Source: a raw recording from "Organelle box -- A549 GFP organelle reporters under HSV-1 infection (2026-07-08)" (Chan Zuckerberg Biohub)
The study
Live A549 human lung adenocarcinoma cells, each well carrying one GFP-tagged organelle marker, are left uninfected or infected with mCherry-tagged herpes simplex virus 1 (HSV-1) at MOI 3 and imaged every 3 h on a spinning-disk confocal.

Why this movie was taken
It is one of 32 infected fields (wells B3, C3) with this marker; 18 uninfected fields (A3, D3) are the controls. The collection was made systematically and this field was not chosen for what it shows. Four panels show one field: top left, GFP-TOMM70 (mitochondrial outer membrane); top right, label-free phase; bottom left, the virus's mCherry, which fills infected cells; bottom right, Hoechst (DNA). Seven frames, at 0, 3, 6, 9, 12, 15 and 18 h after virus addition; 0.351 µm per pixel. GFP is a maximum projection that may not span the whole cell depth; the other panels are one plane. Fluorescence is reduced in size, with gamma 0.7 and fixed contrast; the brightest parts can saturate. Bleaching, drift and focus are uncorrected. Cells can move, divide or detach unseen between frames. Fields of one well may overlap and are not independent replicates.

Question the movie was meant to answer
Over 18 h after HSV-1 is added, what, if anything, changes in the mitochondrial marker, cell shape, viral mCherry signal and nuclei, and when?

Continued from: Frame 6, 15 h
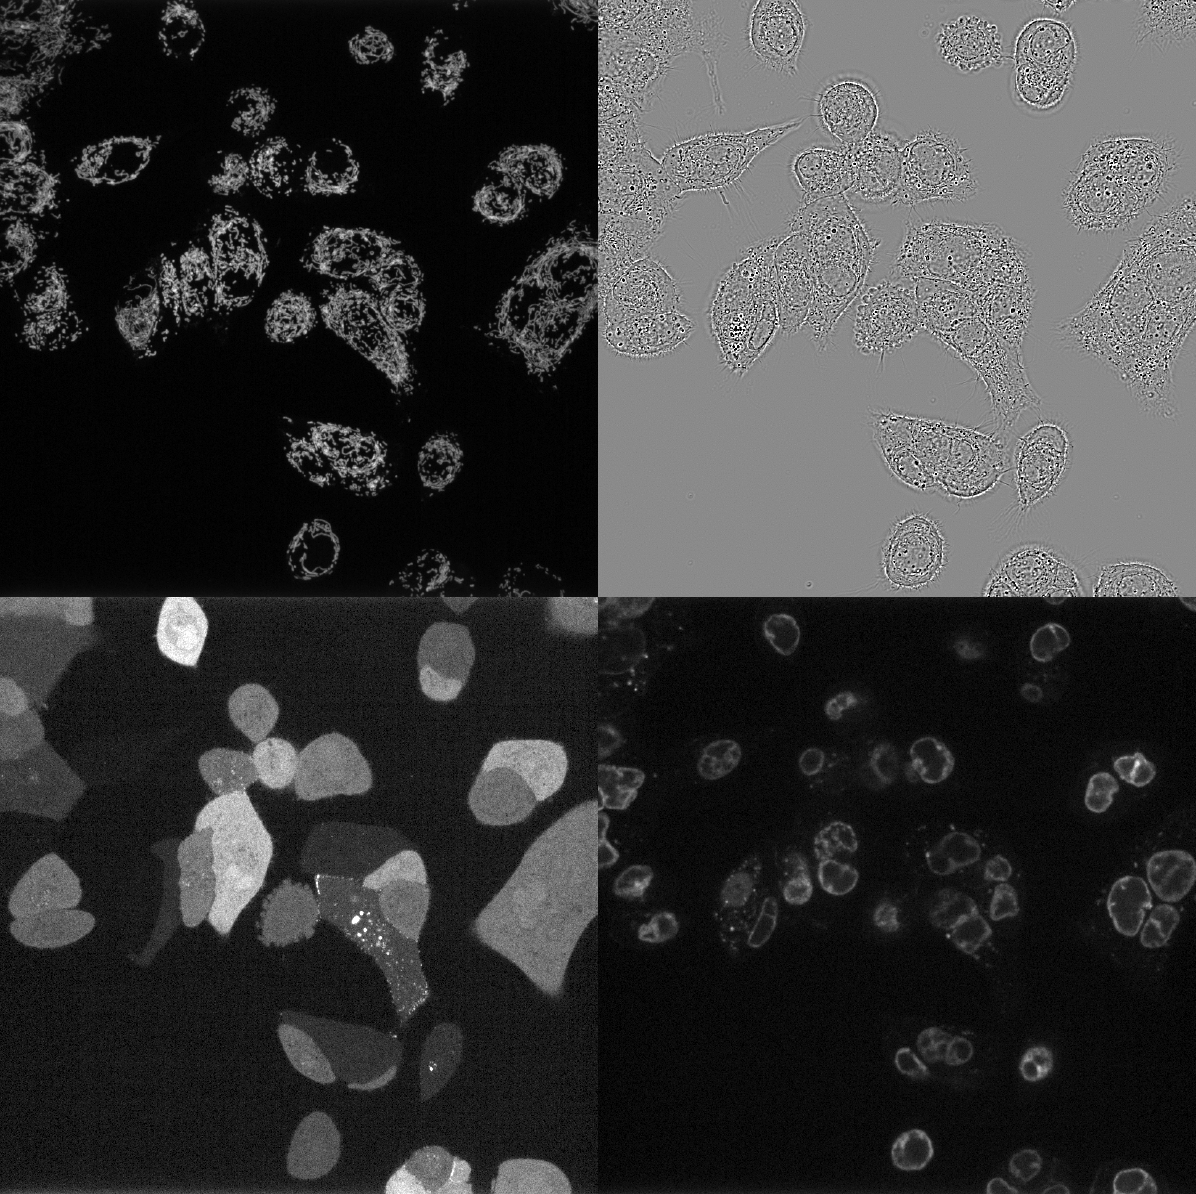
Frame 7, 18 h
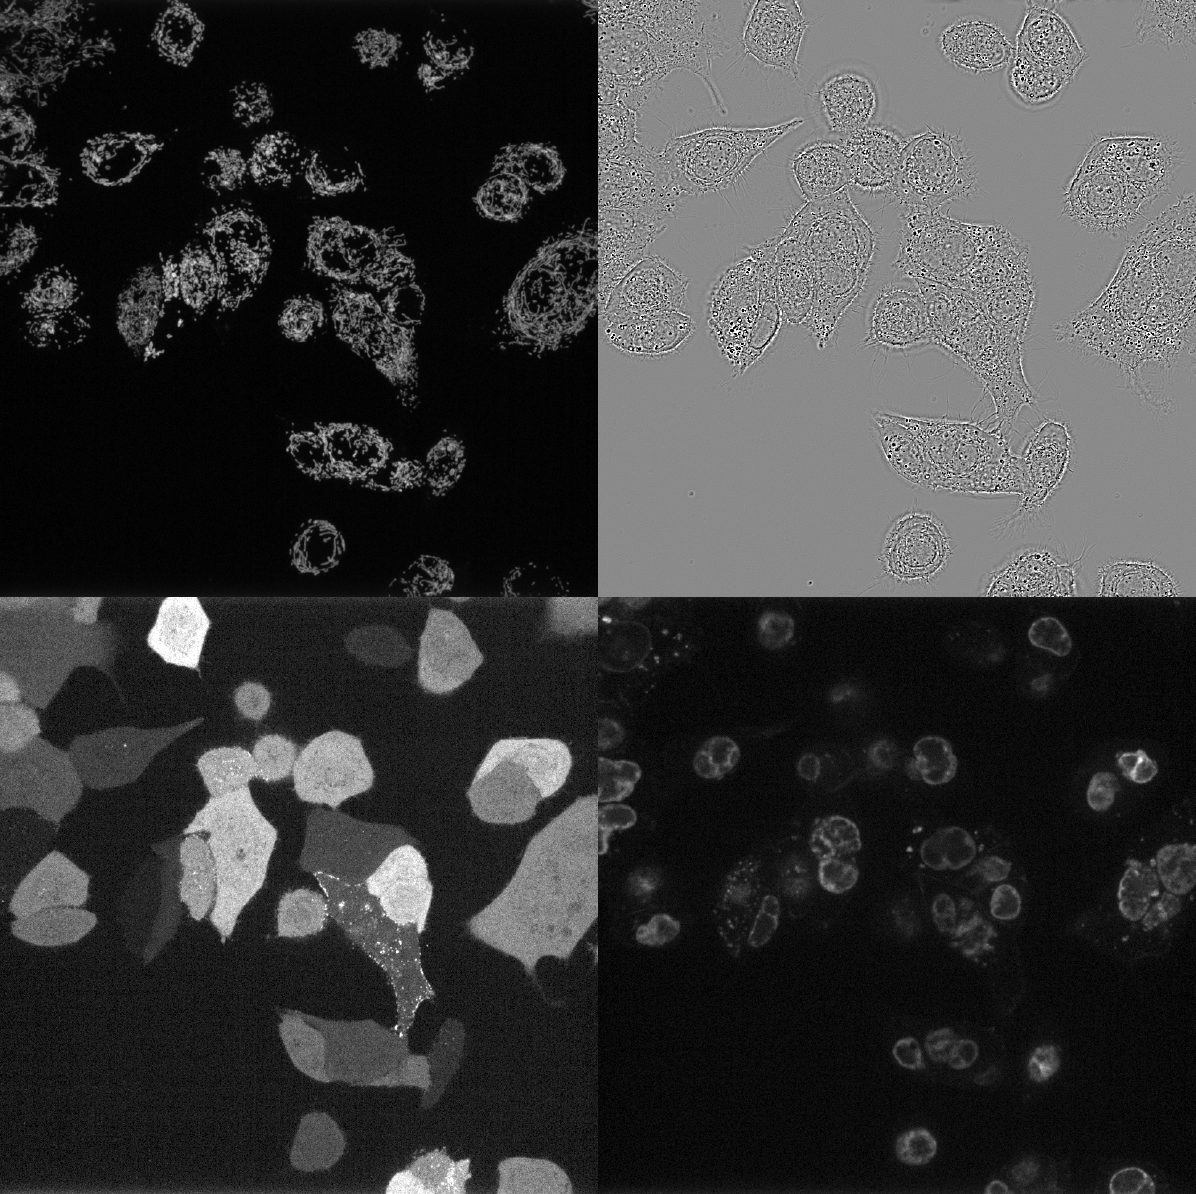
Late infection is completing its spread: two cells barely above background at 15 h, the spindle-shaped cell left of the island and one beside the upper-right pair, are now clearly if weakly positive. The spindle cell's nucleus has enlarged dark compartments between chromatin strands, yet its TOMM70 network still encircles it.

In the central punctate cell, a few large mCherry spots have given way to many smaller ones, increasingly lining its margins and cell contacts. HSV-1 is known to deliver progeny to cell junctions (PMC8704881), so egress is plausible, but sorted cargo or particles from neighbours are alternatives.

The beaded cell beside it has lost its bead-lined edge and rounded up, its outline shrinking by roughly 30%. In the upper-right pair the sharp mCherry boundary has become a shallow gradient, mainly because the dimmer cell brightened; fusion, overlap or matched expression could each explain it.

Mitochondria show no uniform collapse. The early lengthening has reversed, and total TOMM70 signal is about half its 0 h level, while uninfected fields hold or gain signal as their cells multiply; the large right-hand cell still keeps long tubules despite marginated nuclei. Most cells remain attached, so lysis is not evident by 18 h.

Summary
HSV-1 turns the host nucleus into a site of viral transcription and DNA replication, while the cytoplasm makes viral proteins. From 0 to 3 h these A549 cells showed no mCherry, but their TOMM70 networks became more tubular, as in two other infected fields and not in three uninfected ones. By 6 h viral expression was faintly detectable in two or three cells, while many others retracted; a few rounded to divide. Expression then spread unevenly, reaching many cells at 9 h, most at 12 h and nearly all by 15–18 h, as expected if genome dose and cascade timing differ between cells. From 9 h chromatin was pressed into rims around dark interiors, consistent with growing replication compartments, and by 15–18 h this was widespread. Some neighbouring cells probably fused from 9 h. The early mitochondrial lengthening reversed after 6 h, though some cells kept tubules. mCherry puncta accumulated in a few cells, and most cells stayed attached.

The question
The movie and its uninfected controls answer most of it. Viral onset and spread are clear (6, 9, 12 and 15–18 h), and so is chromatin margination, convincing at 9 h and common by 15 h; control nuclei show no comparable change. Cell-covered area falls from about 57% to 47% of the field, mostly between 3 and 12 h, and shrinks in all three infected fields, whereas it grows in all three uninfected ones, so retraction accompanies infection even though some rounding is mitosis. TOMM70 tubules lengthen by 3 h, stay long at 6 h, then shorten from 9 h. By 18 h free tubule ends are only slightly denser than in controls, which also drift that way, so late fragmentation is modest by this measure. Total TOMM70 signal halves here but not in controls, where cells multiply; fewer cells, marker loss and rounding out of the imaged depth could all contribute. The large right-hand cell shows that fragmentation is not obligatory. Published work reports both elongation by 8–12 h (PMC11045090) and fragmentation (PMC8609356). Three-hour sampling leaves the order of events within cells uncertain.

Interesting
1. Early onset does not predict the highest expression. The isolated lower cell was among the first positive at 6 h but levelled off from 12 h, whereas the beaded central cell, barely positive at 12 h, was more than twice as bright by 18 h. Expression may have stalled, or genome dose may set the final level. The ranking is fairly clear, the cause is not; per-cell tracking with viral genome counts would test it.

2. Bright puncta appear in only some cells: the spindle-shaped cell beside the lower group from 9 h, the central cell, which rises from about 15 spots at 12 h to 80–90 at 15–18 h, and cells at the lower edge. Here the most striking cells have modest diffuse mCherry, but other infected fields show bright puncta in strong expressers too. They could be assembling virus, aggregates or material taken up from neighbours. Confidence is low for identity; capsid and lysosome labelling with faster imaging would separate these.

3. Probable syncytia form. Two central cells, separate until 6 h, share one outline, one network and even mCherry at 9 h, and the large right-hand outline gathers nuclei from formerly separate cells by 9–12 h. Prior multinucleation does not explain these; overlap still could. Confidence is moderate, because many other neighbours keep sharp boundaries; a membrane label, z-stacks and mixing of two differently labelled populations would test fusion.

